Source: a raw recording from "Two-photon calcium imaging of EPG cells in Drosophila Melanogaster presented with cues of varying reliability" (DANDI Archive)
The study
The authors image EPG head-direction (compass) neurons in head-fixed Drosophila walking on an air-supported ball, and ask how cue reliability shapes the head-direction signal and how cues are combined and learned.

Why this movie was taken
It is one of many recordings, not chosen for what it shows. A bright stripe rotates around the fly in open loop, regardless of her turns; its speed, direction and position are not in the file. Adult female, fly 68, 60D05/GCaMP7f; GCaMP7f brightens with calcium, a proxy for activity. The protocerebral bridge, a row of glomeruli whose halves each map all directions, runs across the frame. Top: two-photon fluorescence, mean of 12 planes. Bottom: same view, rise above each pixel's 20th percentile; leftover brain movement also shows there. Two volumes averaged per frame, about 0.22 s apart, 0 to 29.88 s; in-plane motion corrected, smoothed, fixed contrast. Depth is lost; the view is rotated and may be mirrored; no scale. Ball heading (to 27 s): turning about 44° one way by 4 s, constant until about 10 s, then turning, mostly the other way, with reversals.

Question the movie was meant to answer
Where in the bridge is EPG activity, and does it change over time while the stripe rotates independently of the fly?

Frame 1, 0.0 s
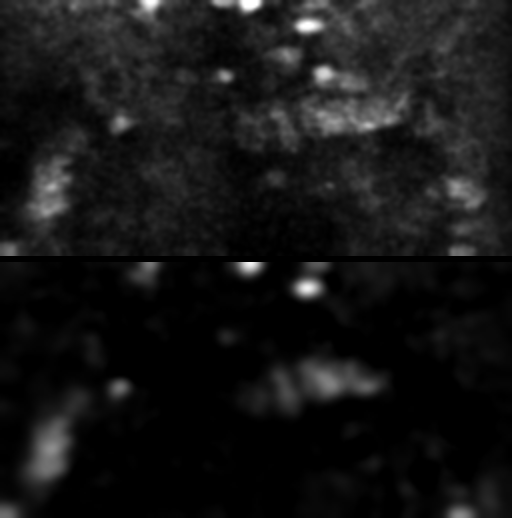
EPG neurons are the fly's compass cells. From other work, their dendrites tile the ring-shaped ellipsoid body, and each sends its axon to one glomerulus of the protocerebral bridge (PMC5440168). Local excitation and broad inhibition keep a single bump of activity on the ring. Because left and right EPG sets project to opposite halves, that bump appears in the bridge as two peaks, one per half. Turning signals shift the bump, while visual inputs through ring neurons anchor it to landmarks. Here the stripe rotates regardless of her turns, so these two sources conflict, and the bump's movement could show how much each one counts.

At the start, the compass already holds a direction. GCaMP7f calcium is high in the glomeruli at the outer end of one half and in a group near the middle of the bridge, extending into the other half, with quiet glomeruli between them. This spacing fits two copies of one bump, although the midline is not marked. The opposite outer end is visible in raw fluorescence but barely rises above baseline, so its axons are probably near resting activity. The compact bright spots beyond the bridge are probably EPG cell bodies; their calcium may follow the bump, but where they lie does not map direction. One frame cannot tell whether stripe or self-motion set this direction.

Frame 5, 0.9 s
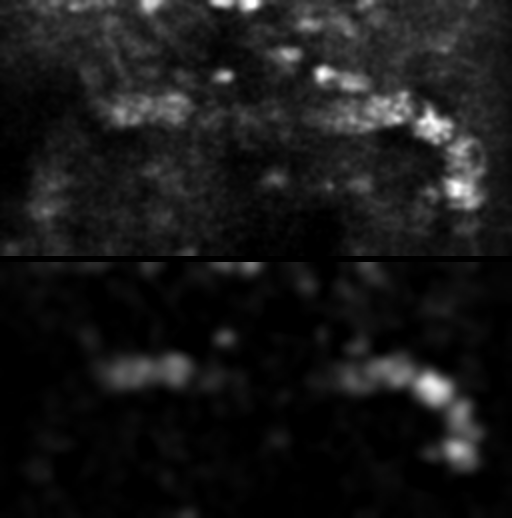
The compass bump is moving: both bridge copies shift along the row in the same direction, as expected when one bump travels around the ring. In one half, calcium falls in the outer-end glomeruli while a group closer to the midline brightens, mainly after 0.4 s. In the other half, the peak leaves the medial glomeruli and spreads outward, reaching the bend and outer arm by 0.9 s. The two copies stay similarly spaced, which supports the one-bump reading. The shift spans about three glomeruli, well over 100° of the ring, while the ball turns about 9° in the first second, so the stripe may be pulling the bump, though its motion is unknown. Visual ring neurons are GABAergic (PMC12724720), so they probably steer the bump by inhibiting EPGs behind it and releasing those ahead; lingering GCaMP7f would blur the handover.

The handover is not a clean sweep. From 0.2 s the far outer end of the second half is lit ahead of its neighbours, and the innermost glomeruli of the first half rise faintly too. Those places share nearby ring directions, so activity probably occupied two directions briefly, as when a ring-attractor bump jumps instead of sliding (modelled in PMC5306390). Brain movement in the first frame may hide how this began, but not the lead that lasts to 0.4 s.

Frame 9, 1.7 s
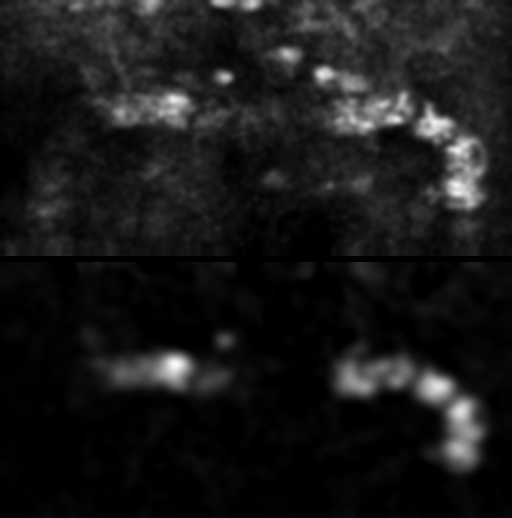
The compass bump keeps moving the same way along the bridge, but more slowly, by about one glomerulus. In one half the EPG peak concentrates in the medial glomeruli of the active group, and a faint neighbour closer to the midline starts to brighten. In the other half, calcium peaks at the bend, then eases while the outer arm rises, as expected if axons further along take over.

That second half also becomes broader: from about 1.3 s its more medial glomeruli brighten again, so activity spans most of its length, with no matching gain in the first half. This weakens the simple picture of two matching copies. The bump may be broadening as stripe and self-motion inputs pull on different ring positions, but tissue moving in depth could also favour one half. The outermost glomerulus dips and recovers, so its flicker alone does not show bump movement. One glomerulus is roughly 45° of the ring, probably more than she turned meanwhile.

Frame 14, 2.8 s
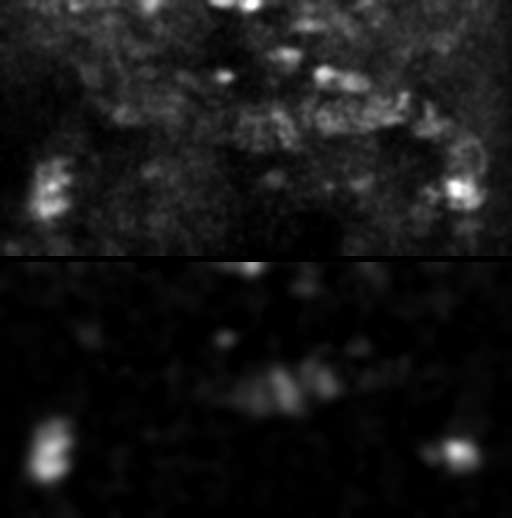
The compass bump has wrapped around the seam of the bridge map. From other work, each half's innermost and outermost glomeruli represent neighbouring ring directions, so a bump leaving one end should re-enter at the other. In the first half, the EPG group falls toward baseline as calcium appears near the midline and at the previously quiet outer end; in the second, activity withdraws to the outermost glomerulus as medial ones begin to brighten. Most of this handover occurs between 2.0 and 2.4 s; then the pattern holds.

The broad activity has cleared, probably as inhibition silenced the old positions. This arrangement resembles the opening one, so the bump has probably made nearly a full lap, far beyond the ball turn. That strengthens the case for visual drive, though unanchored drift remains possible.

Here the second half's outermost glomerulus is the last of its half to fade, as the order around the ring predicts, unlike its early brightening at 0.2 s.

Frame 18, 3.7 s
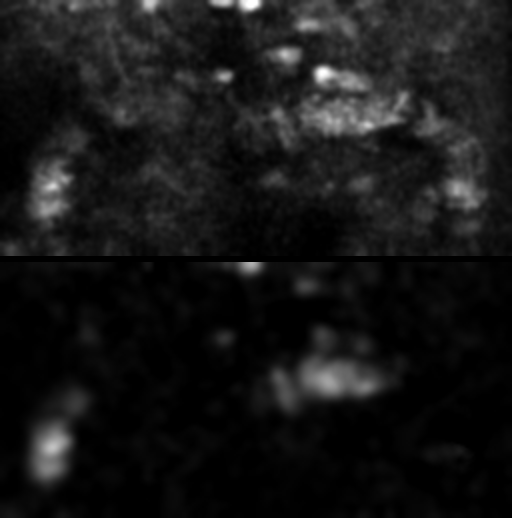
The compass bump has left the seam and moves on in the same direction. In the second half, the outermost EPG axons fall to near baseline by 3.5 s, while medial glomeruli brighten one after another outward. In the first half, the outer end stays active, its peak edging inward as the next glomerulus begins to brighten; the weak activity just across the midline fades. Both copies are thus advancing together.

The outermost glomerulus dims over about 0.6 s, gradually enough that lingering GCaMP7f may account for much of the tail; those axons could have been inhibited earlier. Two compact spots beside the medial group also rise by 3.5 s, perhaps cell bodies of the newly recruited EPGs.

This pattern matches the opening one better than at 2.8 s, when the second half's outer end was still bright. A lap in roughly 3.7 s, against a 44° turn, again favours visual drive, although without the stripe's position drift remains possible.

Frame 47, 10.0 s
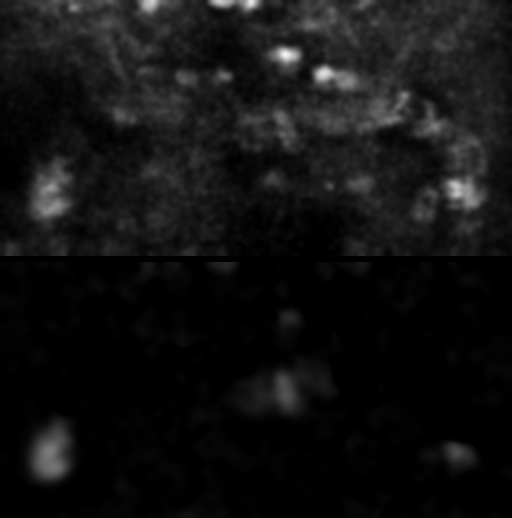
The compass keeps circling although the fly is no longer turning. Both EPG copies pass the bends near 4.9 s and reach the seam by 6.1 s, then go round again, passing the bends near 8.7 s and reaching the seam by 10.0 s. A lap still takes about 3.8 s. With heading constant since about 4 s, self-motion cannot account for this. Ring neurons driven by the stripe are probably moving the bump; regular internal drift is less likely, though stripe position is missing.

The bump also weakens. Calcium at the second half's bend is about half as high at 8.7 s as at 4.9 s, and the seam groups at 10.0 s are well below their level at 2.4 s. In other work bump amplitude rises with turning speed, partly through dopamine (PMC9729112), so stillness has probably lowered EPG gain, after a delay, since the 4.9 s pass was still strong.

The handover to the bends is again not a clean sweep. From 7.4 to 8.1 s calcium fades in the second half's medial group while its outermost glomerulus and the inner glomeruli of the first half light together; only then do the bends brighten. Because both halves take part, the bump probably split or jumped across the ring, which explains the outermost glomerulus better than a differently tuned cell type would.

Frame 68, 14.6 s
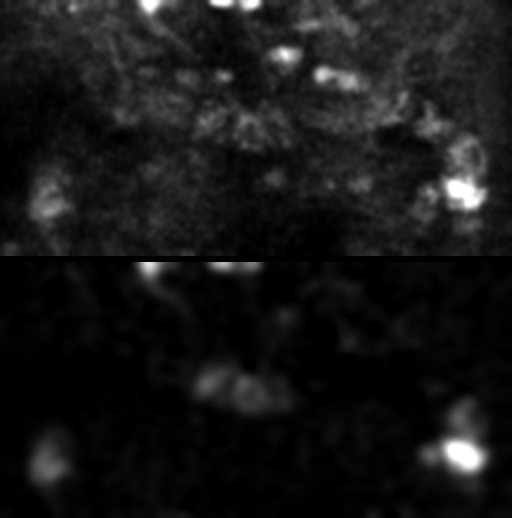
The compass makes roughly another full turn in the same direction, then slips back. EPG activity leaves the seam for the second half's medial group by 11.1 s and is back at the seam by about 14.0 s, with the outer end of the first half and the midline glomeruli lit again. By 14.6 s that outer end has dimmed, while more medial glomeruli of the first half and the outer end of the second have brightened, opposite to the usual order; the backstep is roughly 30° of the ring. The fly turns by a similar angle between 14 and 15 s, so self-motion may be competing with the stripe's pull, although a change in stripe motion could do the same.

The bump also jumps and strengthens within the lap. At 11.6 to 11.8 s calcium is weak and shared: the second half's medial group fades while its outermost glomerulus and the first half's inner glomeruli light up. By 12.2 s two strong peaks stand near the bends, and they advance only a little by 13.1 s. The peak at the second half's bend is about twice that of the previous pass. Turning resumes between 11 and 12 s, so movement or arousal has probably raised EPG gain.

The second half's outermost glomerulus lights early once more, but with its partners in the first half, which fits a split or jumping bump.

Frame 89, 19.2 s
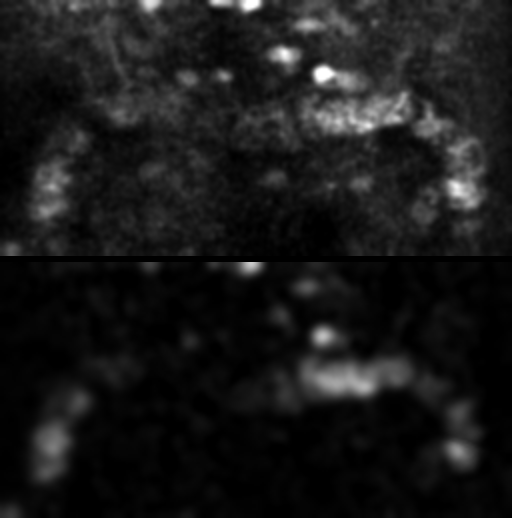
The compass recovers from its backstep and completes another lap in its usual direction, at an uneven pace. By 15.3 s EPG activity is back at the seam, with the first half's outer end bright again. It then advances quickly to the bends by 16.1 s, reaches the second half's outer arm by 17.0 s and returns to the seam by 17.7 s. Counted from the earlier seam arrival near 14.0 s, the lap took about 3.7 s, as before: the backstep and hold were followed by a faster advance, so no lasting delay built up. That is what a landmark would do by pulling a displaced bump back into register, so stripe drive probably still dominates, although variable stripe speed could look the same. Over the next 1.5 s the bump edges only a glomerulus or two onward.

At 19.2 s calcium is broad in the second half, from medial glomeruli faintly to the outermost, while the first half's inner glomeruli rise only slightly. This looks like a weaker, lopsided form of the split seen from 7.4 s and at 11.6 s, since the bump again sits in the medial group. Recurrence at that phase makes depth movement less likely and uneven input to the two halves more so. One compact spot rises with the medial glomeruli, supporting an EPG cell body.

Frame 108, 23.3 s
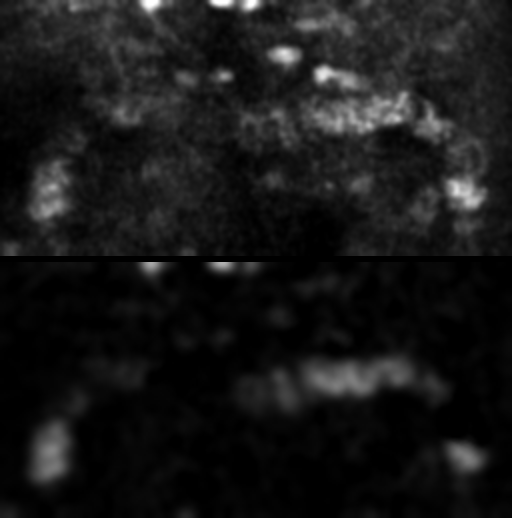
The compass makes nearly one more turn in its usual direction, alternating fast advances with pauses. EPG activity leaves the first half's outer end for its medial group by 19.8 s, while the second half's peak moves to the bend. It edges on until 20.7 s and reaches the seam by 21.4 s. By 22.0 s it has slipped back a little, roughly 25° of the ring: the first half's outer end dims while more medial glomeruli and the second half's outermost one brighten. It waits there until about 23 s, then moves quickly into the second half's medial glomeruli by 23.3 s. Bend to bend the lap took about 3.7 s, so stripe drive probably still sets the average.

This backstep falls at the same place as the one at 14.6 s, but the fly turns only about 3° between 21 and 22 s, so self-motion now looks a less likely cause. The stripe may be passing a position where it drives ring neurons weakly, such as behind the fly, or its speed may vary.

The second half's outermost glomerulus goes quiet while the bump is at the bends, peaks near the seam and fades afterwards, as its place on the ring predicts.

The compact spot stays dim as medial glomeruli brighten at 23.3 s, so my 19.2 s link was too simple; its cell may prefer a slightly later direction.

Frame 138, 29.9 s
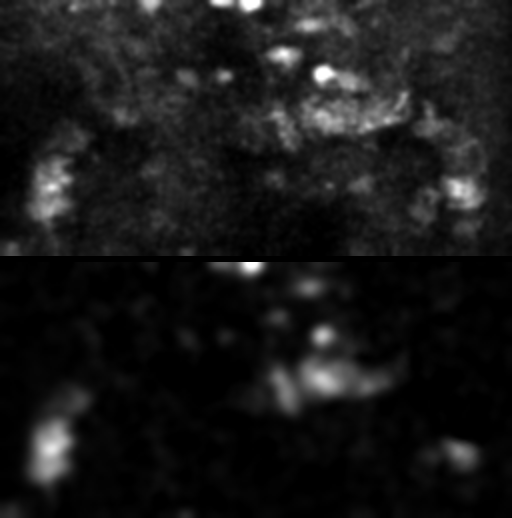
The compass makes almost two more laps in its usual direction and ends just past the seam. Both EPG copies pass the bends near 24.3 s, reach the seam by about 25.1 s and linger there until 26.2 s, then pass the bends again near 27.9 s and are back at the seam by 29.0 s. By 29.9 s activity is re-entering the second half's medial glomeruli. Seam to seam the lap takes about 3.7 s, the earlier pace, while the ball turns back and forth by a few tens of degrees at most, so stripe drive remains the likeliest cause; the heading record ends at 27 s and cannot test the last part.

At 28.6 s, calcium is weaker and shared between old and new positions, including the first half's outer end. Activity probably grew ahead while inhibition silenced the old site, though lingering GCaMP7f exaggerates the overlap. The change from bends to seam is complete within about 0.5 s, closer to a jump than to a slide.

The second half's outermost glomerulus again joins as the bump reaches the seam, as its place on the ring predicts. The compact spot peaks near 28.5 s and stays bright after the medial glomeruli go quiet; slow calcium clearance from an EPG cell body could explain this lag without the later tuning I suggested at 23.3 s.

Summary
EPG neurons hold the fly's heading as one bump on a ring, copied into both halves of the bridge. Here the bump circulates throughout in one net direction, apart from backsteps of about 30° near 14.6 s and 25° near 22 s. Both copies travel along the row, then cross the seam between each half's inner and outer ends. The second half's bend is passed eight times, near 1.3, 4.9, 8.7, 12.7, 16.6, 20.4, 24.3 and 27.9 s, so a lap takes 3.6 to 4.0 s. Within laps the bump pauses, slides or jumps. The beat persists while heading is constant (4 to 10 s) and while she turns with reversals afterwards. Another fly's bump circles every 3.8 s in the same kind of trial; this fly in a second recording and a third fly take about 5.6 and 5.8 s; a closed-loop recording shows no comparable beat. Shared periods point to the stripe's speed, probably acting through inhibitory ring neurons. A fourth open-loop fly, turning heavily, had an irregular, faster beat, so self-motion may matter more when turning is strong.

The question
EPG activity occupies two groups of glomeruli, one per half, and it changes continuously. It is at the first half's outer end and the second half's medial group at 0.0 s, shifts toward the midline and around the bend by 1.7 s, is at the seam at 10.0 s, and is nearly back to its opening pattern at 29.9 s, about eight laps later. Where activity is and whether it moves are therefore answered clearly. Its cause is answered only partly: the lap between 6.3 and 10.0 s, with heading constant, rules out turning as its source, but stripe position is missing, so tracking of the stripe, its lag and any internal rotation cannot be measured.

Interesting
1. Bump strength may follow behaviour. Bridge calcium falls from about 6 s, after the fly stops turning, to roughly half its earlier level, and recovers from 12 s, once turning resumes; the 4.9 s pass was still strong, so the loss lags. Two other flies in open loop are also weakest while still and stronger when turning. Other work links bump amplitude to turning speed, partly through dopamine (PMC9729112). Confidence is moderate, as depth movement could contribute. Test by relating amplitude to turning speed across trials, with a calcium-insensitive reference fluorophore and with ExR2 dopamine neurons silenced.

2. Phase errors are corrected. After each backstep the next bend pass comes close to on time, so the displacement did not accumulate. Both backsteps fall just before the seam, two laps apart, and the fly barely turned at the second, so they may mark one stripe position, perhaps behind her, more than her own turns. Confidence is moderate for the correction and low for its cause. Test by aligning to stripe position, then removing the stripe or silencing ring neurons.

3. The bump sometimes splits or jumps. Near 0.4, 7.4 to 8.1 and 11.6 s, while the bump is in the second half's medial group, that half's outermost glomerulus and the first half's inner glomeruli light together, before the bends do; a weaker, lopsided form recurs at 19.2 s. Because both halves join, a second cell type is not needed. The stripe may drive ring neurons weakly there, freeing a competing peak. Confidence is moderate for the split and low for its cause. Test with stripe-aligned activity of all sixteen glomeruli at full volume rate.

